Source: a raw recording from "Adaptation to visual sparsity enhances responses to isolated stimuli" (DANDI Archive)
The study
The authors use two-photon imaging of genetically targeted motion-vision neurons in the optic lobe of living, head-fixed fruit flies viewing light and dark patterns. They ask whether and how these neurons adapt to stimulus sparsity, that is, whether contrast changes are rare and isolated or dense.

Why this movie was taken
It is one of many recordings covering several cell types; nobody chose it for what it shows, and it may be uneventful. A subset of direction-selective T4/T5 neurons (SPARC labelling; nSyb-PhiC31, R59E08 SPARC-D-GC6f, R42F06) expresses GCaMP6f, brighter when calcium rises. Female, 2-7 days old; one optical plane. Top: fluorescence. Bottom: difference from each pixel's median in this clip (grey none, white brighter, black dimmer). The clip is one minute (0-59.69 s, 195 frames, 4 raw frames averaged in each), starting 9.4 min into a 17 min recording. Times assume 13 raw frames/s; the file also gives a conflicting 3. Stimuli and their times are not recorded, nor is the scale. Background was subtracted, images smoothed, and large alignment jumps undone in 5 raw frames. Speckle is photon noise; remaining whole-image jumps or paired black and white edges may be motion, and faint stripes stray light. Orientation may be rotated or mirrored.

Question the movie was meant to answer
Does calcium in the labelled T4/T5 neurons change during visual stimulation, and if so where, when and in which direction?

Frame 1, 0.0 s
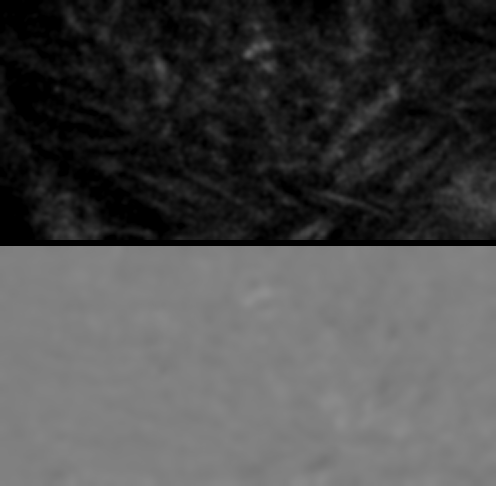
T4 and T5 neurons compute the direction of local visual motion in the fly's optic lobe. From other work, T4 dendrites in medulla layer 10 read brightening (ON) edges and T5 dendrites in lobula layer 1 read darkening (OFF) edges. Each compares excitatory and inhibitory inputs from neighbouring points in space with different delays, so motion in its preferred direction depolarises it and calcium enters. Four subtypes, each tuned to one cardinal direction, send axons to separate lobula plate layers. GCaMP6f reports that calcium, with a decay of several hundred milliseconds, so a passing edge should light a terminal or dendrite briefly. The experiment asks whether such responses depend on how sparse the contrast changes are.

Here the labelled neurons sit near baseline. Their GCaMP6f is dim over a mesh of fine processes, with oblique strands that are probably neurite bundles and diffuse patches that may be neuropil; the plane does not let me assign layers or tell T4 from T5. One small cluster, probably a few neurites or terminals, is brighter than the rest and slightly above its own median, suggesting modest local calcium elevation. Most of the other tissue matches its median, so no widespread response is under way.

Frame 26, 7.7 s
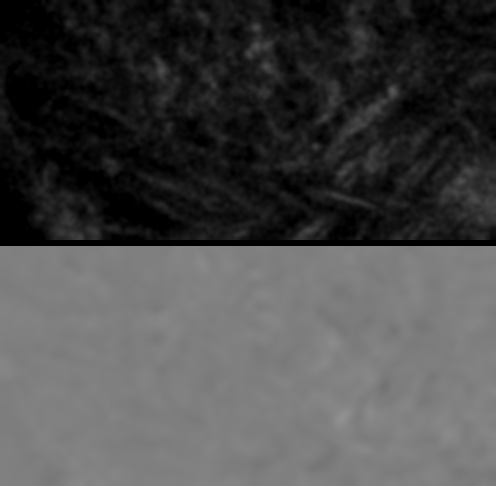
Separate groups of T4/T5 processes took up calcium one after another, then returned to baseline. At 2.2-2.8 s GCaMP6f brightened in beads at the tissue edge, in thin strands and along an oblique chain of neurites far across the field. By 3.4 s those had largely dimmed. At 3.7 s a second cluster of bead-like spots, perhaps terminals or varicosities, brightened along with fine processes at the tissue edge. At 4.0 s came the strongest rise so far, in compact branches near the neurite bundles, with a small round bead and an arched process. Only weak traces remained at 5.2-6.5 s, and by 7.7 s nearly everything matched its median.

The 3.7-4.0 s brightening lacks paired dark edges and fades in place, which favours calcium entry over movement. The 2.2-2.8 s event is less secure because it follows an image disruption that lasted until about 1.8 s, although no dark edges remain by then. Beads and far branches lighting within about 0.3 s would fit a fast edge crossing successive receptive fields, or changing motion directions recruiting different subtypes; without stimulus times I cannot choose. The small cluster bright at the start has faded too, so its elevation was also transient.

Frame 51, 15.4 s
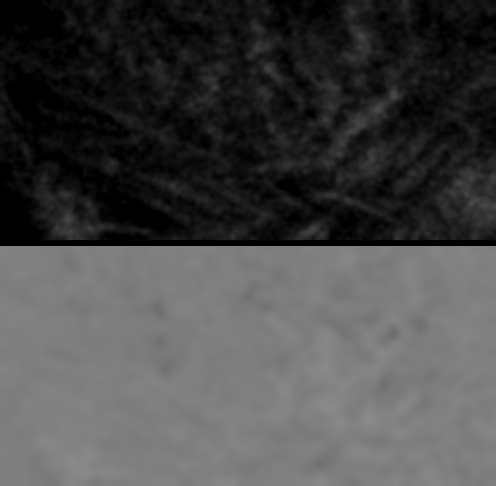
The labelled T4/T5 neurons stayed near resting calcium, with no repeat of the earlier transients. From 8.9 to 11.7 s GCaMP6f matched its median almost everywhere, and the oblique neurite with its brighter tip kept nearly the same signal.

By 15.4 s that tip and a short row of spots elsewhere had dimmed slightly, while nearby processes became faintly brighter. I would not read this as inhibition: fine structures blur at the same moment and similar mottling came and went at 12.9 s, so a small focus shift is more likely. GCaMP6f also reports hyperpolarisation poorly when resting calcium is already low.

In other work T4/T5 cells fire little calcium without preferred-direction motion, so this quiet could mean a blank or static screen, motion in the null direction, or edges outside these receptive fields. The quiet is continuous: no group of processes rose even briefly between 8 and 15 s.

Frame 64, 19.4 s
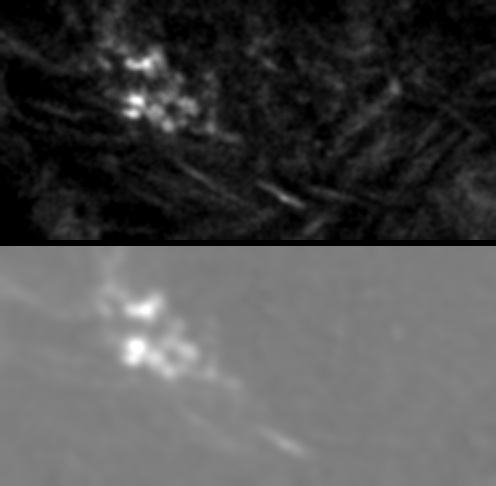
A wave of calcium is passing through neighbouring T4/T5 processes, as expected when a moving edge crosses their receptive fields in turn. GCaMP6f rose first in one oblique neurite at 16.0 s, then in parallel strands beside it as the first dimmed. Beaded processes, perhaps terminals or varicosities, lit at the tissue edge by 17.2 s. The active group then moved inward, becoming largest and brightest at 19.4 s as the beads nearest the edge faded. Curved neurites at the tissue margin peaked around 18.8 s, and another strand farther in lit at 19.4 s.

The oblique neurite with the brighter tip stayed in place and most other tissue held its median, so neither tissue movement nor a global brightness change explains this. Because the optic lobe maps visual space, neighbouring columns should respond in sequence. This favours a travelling edge over the switch between direction subtypes I considered earlier, though spontaneous activity remains possible without stimulus times.

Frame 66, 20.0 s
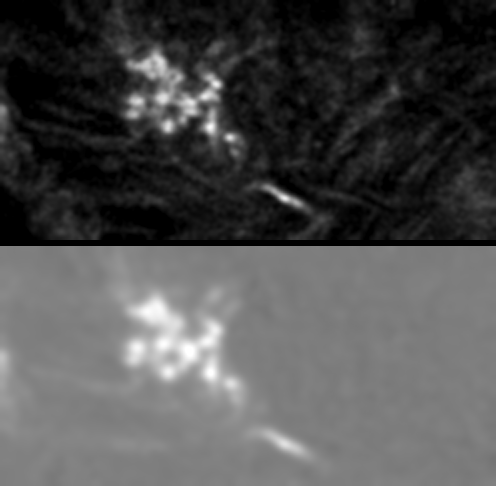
The calcium wave is still advancing through the T4/T5 array, recruiting new processes faster than the earlier ones recover. In the beaded cluster, the outermost pair was brightest at 19.4 s and has partly dimmed by 20.0 s. The beads farther inward rose through 19.7 s and are now among the brightest, and fine processes just beyond them are starting to light. Each bead holds its place while its GCaMP6f changes, so the front advances by recruiting new processes rather than by tissue drift. The broad active patch is probably partly indicator lag, since GCaMP6f outlasts the calcium influx.

The neurites show the same handover: a thin strand dims as the oblique one farther in brightens. These may be the axons of successively activated neighbouring columns, but I cannot trace them to particular beads. A separate patch at the opposite tissue margin also brightens by 20.0 s, so activity is not confined to one front. It could be another arbor of the responding cells or a different subtype.

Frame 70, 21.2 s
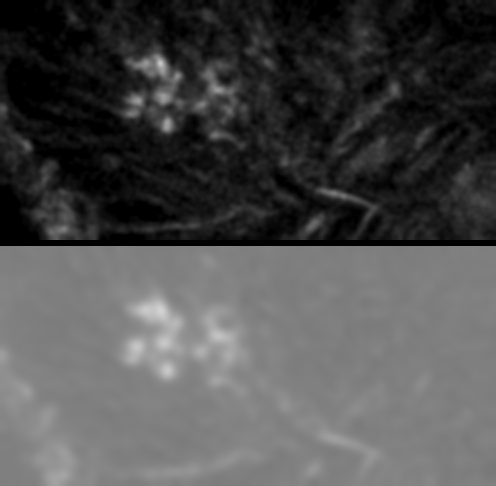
The calcium wave has weakened but keeps travelling, with T4/T5 processes now recovering faster than new ones are recruited. The bright oblique neurite loses most of its GCaMP6f signal between 20.3 and 20.9 s, compatible with influx ending and the indicator decaying. The neurite beyond it then lights, and by 21.2 s a long thin strand and fine, ring-like processes past the inner beads have risen, more weakly than their predecessors.

At the opposite tissue margin, the active patch also progresses along the edge, reaching a new region by 21.2 s. Two ordered sequences together favour one moving edge mapped in two arbor regions, perhaps dendrites and terminals, though I cannot assign them.

Recovery is not simply first in, first out: several earlier beads stay bright while inner beads that peaked later have faded. Indicator lag alone, which I proposed for the broad patch, does not explain this. Those beads may have had larger calcium loads, slower clearance or continuing input.

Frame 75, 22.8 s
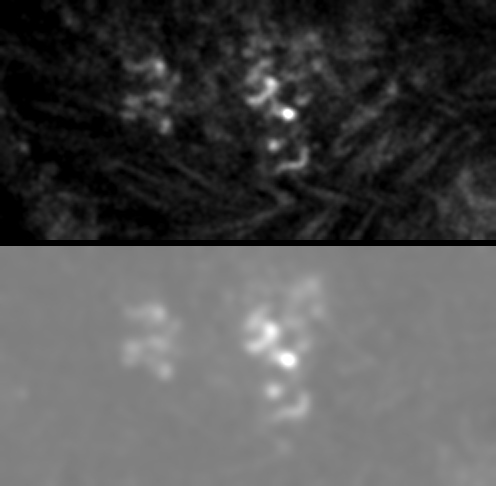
The same calcium wave strengthens again as it reaches T4/T5 processes farther inward, so the weakening a second earlier was a thin stretch rather than the end of the response. The inner processes lit at 21.2 s fade into a diffuse haze by 21.8 s. One compact process beyond them then flares at 22.2 s, curled neighbours join at 22.5 s, and by 22.8 s the peak lies in a bead beside them, with another bead and a hooked process lighting toward the neurite bundles. The first flare is already dimming. The front advances steadily across this dimmer stretch, so it may simply hold fewer labelled or in-plane processes, as expected when only a subset of cells carries the indicator. Discrete recruitment probably means separate terminals or arbor branches crossing threshold as the edge reaches their receptive fields.

The long strand, bright neurites and opposite margin decay without matching new activity, which weakens my two-arbor idea unless their successors lie outside this plane. The beads of the first large cluster, which lit at 19.4-20.0 s, fade slowly while holding their places, still elevated about three seconds after brightening. The beads at the tissue edge that lit before them, by contrast, recovered within about a second. That slow fade outlasts GCaMP6f decay, favouring sustained input or slow clearance.

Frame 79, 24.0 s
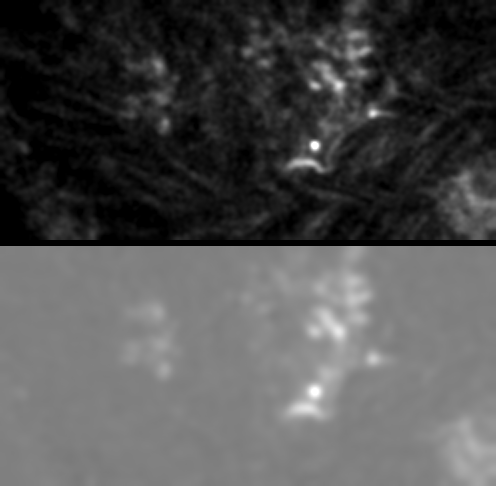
The calcium wave has moved on to the next set of T4/T5 processes. The curled processes fade by 23.4 s, and the bead that peaked around 22.8-23.1 s is down to about a quarter of its peak by 23.7 s. Ahead of them an oblique strand lights at 23.4 s and a bead with a fine tail strengthens. By 24.0 s a new bead and an arched process, beside the now-dim hook, are among the brightest, with short stacked branches active level with and slightly ahead of them. The old bead fades in place as the new one rises, so this is recruitment, although a slight focus shift may alter the hook and arch.

A diffuse patch beyond the neurite bundles also rises from 23.4 s. It may be a second arbor region of the responding cells, so my two-arbor idea regains some support, but continuity is not visible.

The old bead's quick recovery fits GCaMP6f decay. The beads of the first large cluster remain faintly elevated more than four seconds on, which strengthens the case for prolonged input or slower local clearance there, rather than indicator lag.

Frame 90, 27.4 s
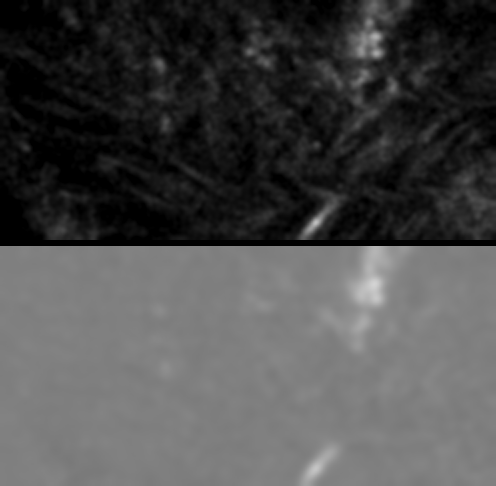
The calcium wave sweeps into the last branches of the T4/T5 array without reversing. The short stacked branches level with and just beyond the bead and arch flare at 24.3-24.6 s. The bead and arch are nearly dark by 25.2 s, while activity passes to neighbouring branches, and by 25.8 s the peak lies in a compact group still farther along. That group fades from 26.8 s, leaving weak GCaMP6f signal at 27.4 s. The peak also shifts away from the neurite bundles here, but processes at both ends of the previous band peak within about half a second of each other, and responding arbors beyond it are found only on the side away from the bundles. The final swerve therefore probably follows where the labelled arbors lie, rather than a change in motion direction. From the edge beads to these branches the front takes about eight seconds.

An oblique neurite across the bundles rises from 24.6 s and stays bright at 27.4 s as the branches decay. It could be an axon of responding cells, but its persistence suggests prolonged input or slow clearance there.

The diffuse patch fell back by 24.6 s without following the branches, which weakens my two-arbor idea. The beads of the first large cluster are now almost at baseline, so their elevation was prolonged but reversible.

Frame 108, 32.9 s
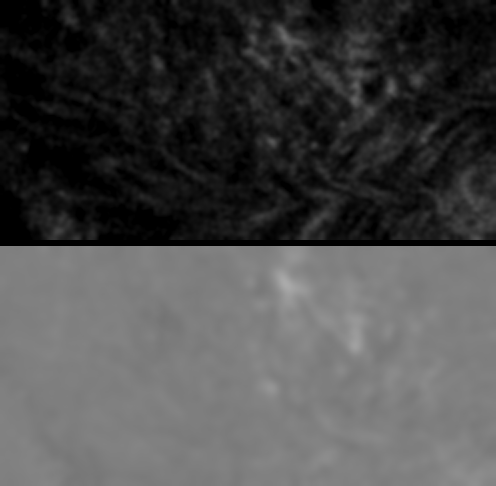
The T4/T5 burst ends and the labelled cells return towards rest, but one oblique neurite loses its calcium much more slowly. The compact branches lose nearly all their GCaMP6f elevation by 28.3 s, while this neurite is still raised at 29.2 s, weaker at 31 s and near baseline by 32.0 s. Its signal also swings with a focus cycle of about two seconds, so I read its dips and rebounds as focus; compared at matched focus, it declines gradually. Slow clearance or slowly waning input would both fit. Outlasting the branches by two seconds or more makes it less likely to be their axon; it may be another cell.

From 32.3 s a short process between the first large bead cluster and the branches brightens, growing through 32.9 s. It was not elevated at 29.2 or 31.1 s in similar focus, so a new local calcium rise is likely. Processes nearer the bundles also rise faintly at 32.6-32.9 s, slightly beyond their usual focus swing, so they may be starting to respond too.

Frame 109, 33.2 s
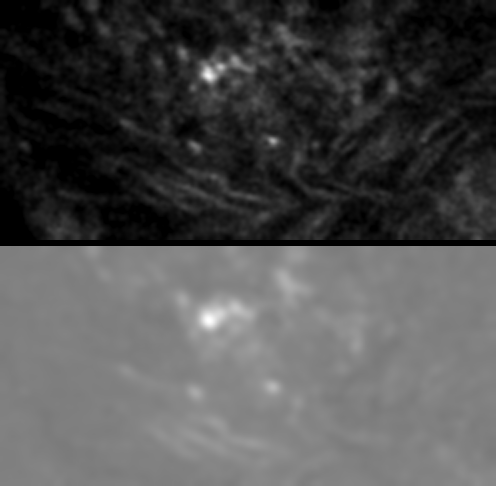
T4/T5 activity spreads abruptly from the one short process to a new group of cells. Within about 0.3 s, a compact bead and its smaller neighbours, probably terminals or varicosities, go from near baseline to the strongest GCaMP6f signal in the field. Several parallel neurites across the tissue from them rise more weakly, as do two isolated spots, one of which was already slightly elevated. Such a fast rise fits abrupt calcium entry. The parallel neurites may be axons or cell-body fibres of co-activated columns, but I cannot trace them to the beads.

Unlike the stepwise wave from 16 s, these scattered sites in the middle of the array rise within one frame interval. A fast motion edge, or one crossing several receptive fields together, could do this. Resting texture also shifts, but that phase of the focus cycle normally dims the thin neurites, so their rise is calcium rather than focus. The bead cluster's large gain without a matching dark edge points the same way.

The short process that had been rising over the past second is brightest now, supporting my reading of a calcium rise there.

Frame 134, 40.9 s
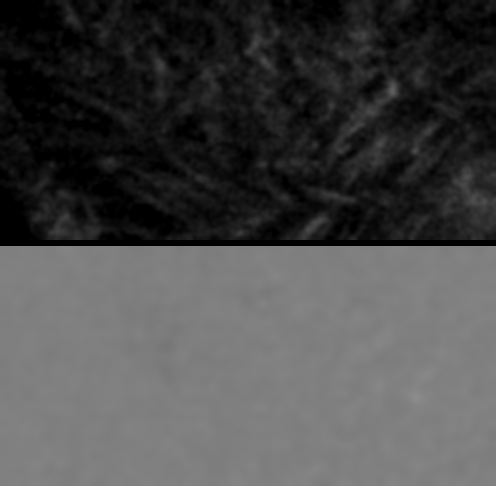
The brief T4/T5 response spreads outward from the middle of the array before it ends. At 33.5 s, as the bead cluster fades, beads at the tissue edge and the compact branches near the neurite bundles both rise. The branches peak at 33.8 s, joined by oblique neurites around the bundles that are brightest at 33.8-34.2 s and recover over about the next second. By 34.5 s the bead cluster, the isolated spots and the parallel neurites have nearly lost their GCaMP6f elevation. The cluster's fall, by more than half in each frame, fits a short calcium influx followed by indicator decay, with none of the seconds-long tail seen in some beads of the previous burst.

Middle first, then both flanks within about 0.6 s, is a different order and a much faster spread than the wave from 16 s. A faster or differently directed edge, or a change over a wide area, could produce it.

The short process that lit first recovers more slowly, with a second weak rise at 35.4-36.6 s before it nears baseline at 37.2 s, which may mean renewed weak input. From 38.5 to 40.9 s the cells rest, probably without an effective stimulus.

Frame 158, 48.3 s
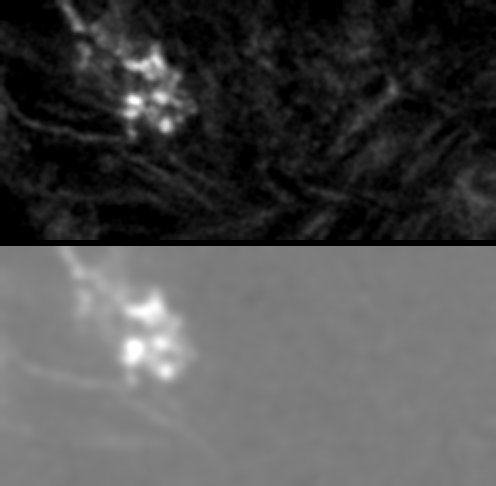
The T4/T5 neurons leave rest in another ordered burst of calcium, probably as an edge crosses their receptive fields. They stay near baseline through 45.5 s, then one bead at the tissue edge lights faintly at 45.8 s and flares with a second bead by 46.2-46.5 s. Curved neurites at the tissue margin, thin parallel strands and a small group of beads farther in follow at 46.5-47.1 s. By 48.3 s the brightest curved neurite has dimmed and a similar one beside it glows weakly, while more and brighter beads, probably terminals or varicosities, are active farther inward, joined by a new oblique process.

Because different structures gain and lose GCaMP6f signal in turn while the neurite with the brighter tip and tissue beyond the bundles hold baseline, calcium entry explains this better than drift or focus. Edge beads, then margin neurites, then beads farther in is the order the wave took from 17.2 s, favouring a repeated stimulus path over random spontaneous firing. The oblique neurites that opened that earlier wave did not light ahead of the beads this time, so they may belong to cells driven by something else. Neurites and beads may belong to the same columns, but I cannot trace them.

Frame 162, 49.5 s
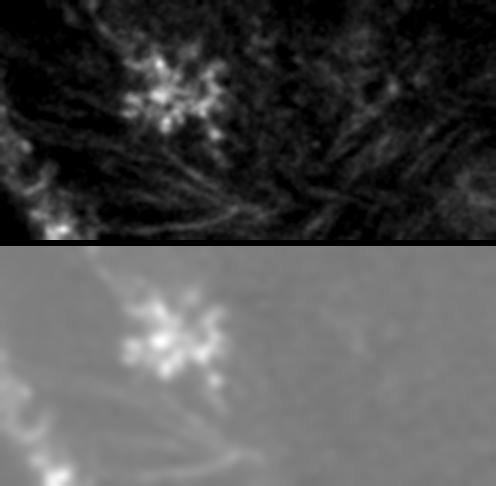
The calcium wave now advances in parallel through three parts of the T4/T5 array, as a moving edge would produce if successive columns were represented in each. In the beaded cluster, GCaMP6f in the outer beads fades after 48.3 s, a central bead peaks around 48.6-48.9 s, and by 49.5 s curled processes farther inward have lit. Between the cluster and the opposite tissue margin, the curved neurite dims while strands beside it rise, followed by a long neurite still farther along by 49.2-49.5 s. At that margin, activity spreads along the edge from 48.6 s and ends in a bright patch at 49.5 s.

This matched progression supports two parts of the same cells responding in each region. At the margin, the indicator outlines rounded dark centres, which looks more like cell bodies with unlabelled nuclei than dendrites. In other work T4 and T5 cell bodies sit in the lobula plate cortex and send fibres across the lobula plate to their dendrites (PMC6797552). The margin may therefore be that cell-body layer, and the neurites between it and the beads cell-body fibres of the same columns, though I cannot trace them end to end.

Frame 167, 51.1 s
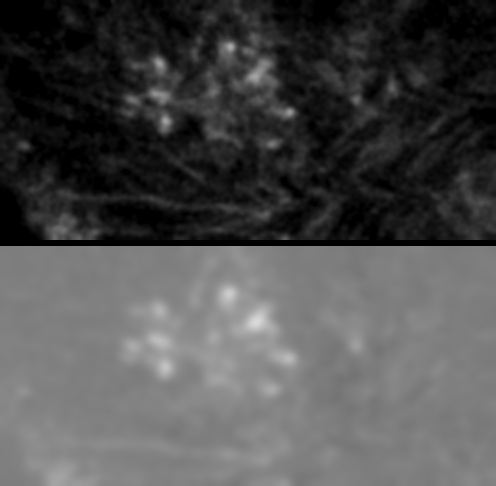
The calcium wave keeps moving inward through the beaded T4/T5 processes while its counterpart at the opposite margin dies away. The curled inner processes peak at 49.8-50.2 s, then fade as separate beads farther inward light from 50.8 s and dominate by 51.1 s, as expected if an edge reaches successive columns.

At the margin, the bright patch and the long neurite reaching it strengthen together around 49.8-50.2 s and decline together. This supports a shared origin, with the neurite probably a fibre joining these margin cells, perhaps cell bodies, to their arbors. A short oblique neurite nearer the bundles peaks at about 50.5 s. The margin response may simply have left the imaged field. A second long strand appears at 50.8 s as resting texture shifts, so focus could contribute to it.

Four earlier beads still glow after the later-peaking curled processes have faded. Slow recovery also marked beads of this cluster in the first wave, which suggests a repeatable local property, such as prolonged input or slower clearance, rather than chance.

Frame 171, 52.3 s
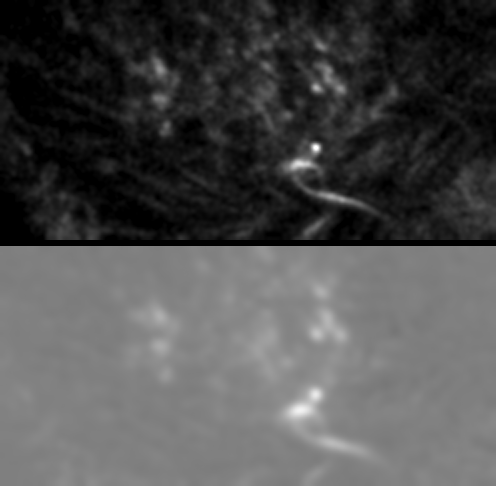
The calcium wave passes through the inner T4/T5 beads and into the next processes toward the neurite bundles. The two beads flare by 51.4 s together with a band of branches beside them, begin to fade, and are almost gone by 52.3 s, a fast recovery compatible with brief calcium entry and GCaMP6f decay. A curled process beyond them lights next. By 52.0-52.3 s a hooked process, a thin neurite and a small round bead dominate, while a separate group of branches rises alongside.

The hook appears continuous with the neurite, and both rise together, so they are probably a terminal or arbor branch and the fibre serving it, although overlap in this plane is possible. Bead, hook, then branches resembles the order in the first burst, which favours a repeated stimulus path. The front here is a broad band, with structures across its width recruited within a fraction of a second, as expected if columns sharing one edge position lie side by side.

The beads of the first large cluster remain faintly elevated, again recovering slowly.

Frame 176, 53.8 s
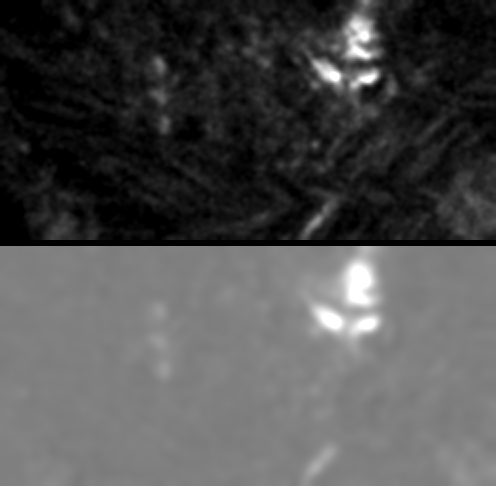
The calcium wave reaches the far branches of the T4/T5 array, continuing in the direction it has held since it began. The hook, its neurite and the round bead lose most of their GCaMP6f signal by 53.2 s, while the branch group level with and beyond them flares by 52.9 s. That group stays bright as a compact set farther along the sweep and farther from the bundles ignites between 53.5 and 53.8 s, so recruitment rather than drift explains the advance. This repeats the first burst's path. The peak shifts away from the bundles only where responding arbors are confined to that side, so one steadily moving edge is enough to explain it.

A thin winding process between hook and branches brightens around 52.9 s, then fades with the hook; it may belong to the hook's cell. The oblique neurite across the bundles again rises with the branches, peaks around 53.2-53.5 s and begins to dim, making a functional link more plausible than I allowed. The beads of the first large cluster remain faintly elevated.

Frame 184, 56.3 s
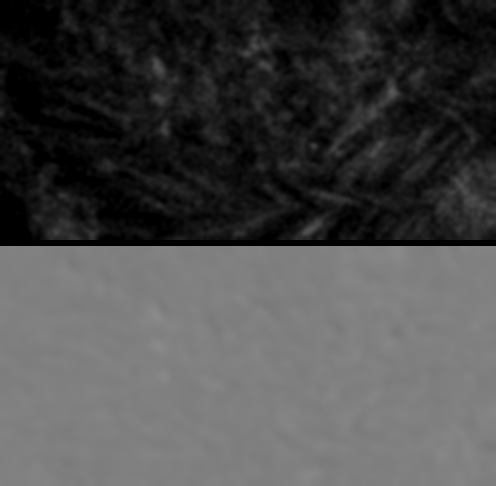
The T4/T5 burst reaches its last branches and ends, probably because the edge has left the imaged receptive fields. The branches nearer the bundles fade first, while the compact group farther away stays bright through 54.8 s, collapses by 55.4 s and matches its median by 56.0 s. A short curved process beside it rises modestly around 54.8-55.1 s and then recovers too, so recruitment continued briefly as the main group decayed. The beads of the first large cluster also reach near-baseline by 56.0 s.

The oblique neurite across the bundles loses most of its GCaMP6f elevation by 54.2 s, before the branches, though a focus shift exaggerates the drop. In the first burst it outlasted them, so its slow decline then was not a fixed property and the functional link I favoured weakens. The diffuse patch beyond the bundles rises weakly at 54.2-54.8 s, later in the sequence than before, so its relation to these branches stays unclear.

Most structures peaked 28.6 s later in this burst than in the first, give or take about 0.3 s, and the front crossed at nearly the same pace. Such a precise repeat strongly favours a repeated stimulus over spontaneous activity.

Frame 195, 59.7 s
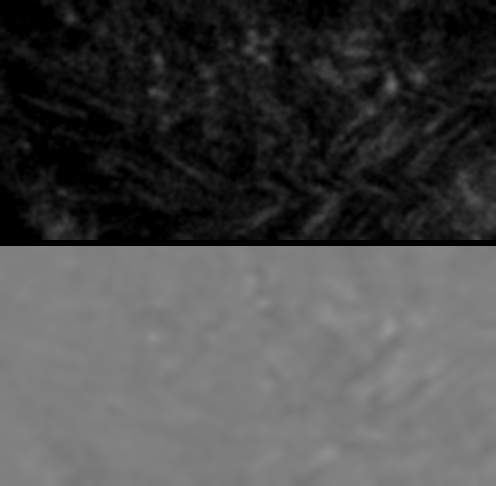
The T4/T5 array is mostly at rest, but one short process beside the neurite with the brighter tip takes up calcium on its own. Its GCaMP6f rises faintly by 57.8 s, peaks as a thin curved process at 58.5 s and is largely gone by 59.1 s. The 56.3 s frame shows similar resting texture without it, so a focus shift alone cannot explain the rise, though one may sharpen the apparent fall. The process meets that tip, and the neurite brightens weakly along its length, so they may be one cell; crossing fibres are also possible. With no neighbours recruited, this could be a spontaneous event or an edge reaching a single receptive field.

The faint mottling around the nearby bundles at 57.5 s and 59.7 s comes and goes with texture, so I would not count it as a response.

Across the minute, clear calcium changes were local, transient increases, with no convincing decrease; without stimulus times, their visual origin remains probable rather than shown.

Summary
T4 and T5 neurons detect local visual motion in the fly's optic lobe. From other work, preferred-direction motion depolarises them and lets in calcium, reported here by GCaMP6f, and neighbouring columns view neighbouring points in space. The labelled cells mostly rested between two kinds of response. Two long waves, beginning near 16 s and 46 s, recruited processes in order. Calcium rose in beads at the tissue edge (probably terminals or varicosities), then in a large bead cluster with neurites and the opposite margin, then in inner beads, and last in compact branches near the neurite bundles. Each structure brightened and faded in place, so recruitment rather than drift moved the activity, and the front crossed in one direction in about eight seconds. Most structures peaked again 28.6 s later, so an edge crossing successive receptive fields, shown twice, probably drove them. Two brief, weaker responses, at 2.2-4.3 s and 32.3-34.8 s, jumped between distant processes within a few tenths of a second and did not share one order. The array was near rest by 30-32 s and again by 56 s, before one lone process lit at 58.5 s.

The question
The movie answers this partly. Calcium clearly changes in the labelled neurons, as local, transient increases: in outer and inner beads, neurites and the opposite margin at 17.2-22.8 s and 46.2-52.3 s, in branches near the bundles at 24.0-27.4 s and 52.6-55.1 s, and briefly in branches and beads at 3.7-4.3 s and 33.2-33.8 s. The 21.2 s and 51.1 s frames show it best, against rest at 0.0 and 40.9 s. I saw no convincing decrease, though GCaMP6f could miss inhibition from a low baseline. Without stimulus times, the precise repeat makes a visual cause likely but does not show it, and the movie cannot separate T4 from T5 or test adaptation to sparsity. A focus cycle of about two seconds makes weak changes uncertain.

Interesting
1. Beads of the first large cluster faded over about two to three seconds in both waves, while edge beads that lit before them and inner beads that lit after mostly recovered with time constants of about 0.3-0.6 s. They may receive prolonged input or clear calcium slowly. I am confident of the difference, less so of its duration, given the conflicting frame rate. Imaging voltage and calcium in the same beads, with timed single edges, would separate these causes.

2. The long waves advanced steadily at nearly the same pace both times, whereas the brief responses spread far faster and, at 33 s, from the middle toward both flanks. The stimulus may have alternated between slow and fast or differently directed motion, or wide-area changes. The difference is secure; its cause is a guess. Receptive-field mapping with edges of known speed and direction would test it.

3. Beads and the opposite margin advanced in parallel, with neurites lighting between them. Rounded outlines with dark centres suggest that the margin contains cell bodies, which in T4 and T5 lie in the lobula plate cortex (PMC6797552), joined to their arbors by cell-body fibres; it may instead be a second arbor region. My confidence is moderate at best, since fibres could not be traced. Volumetric imaging or photoactivating single cells, with timed stimuli, would test this.

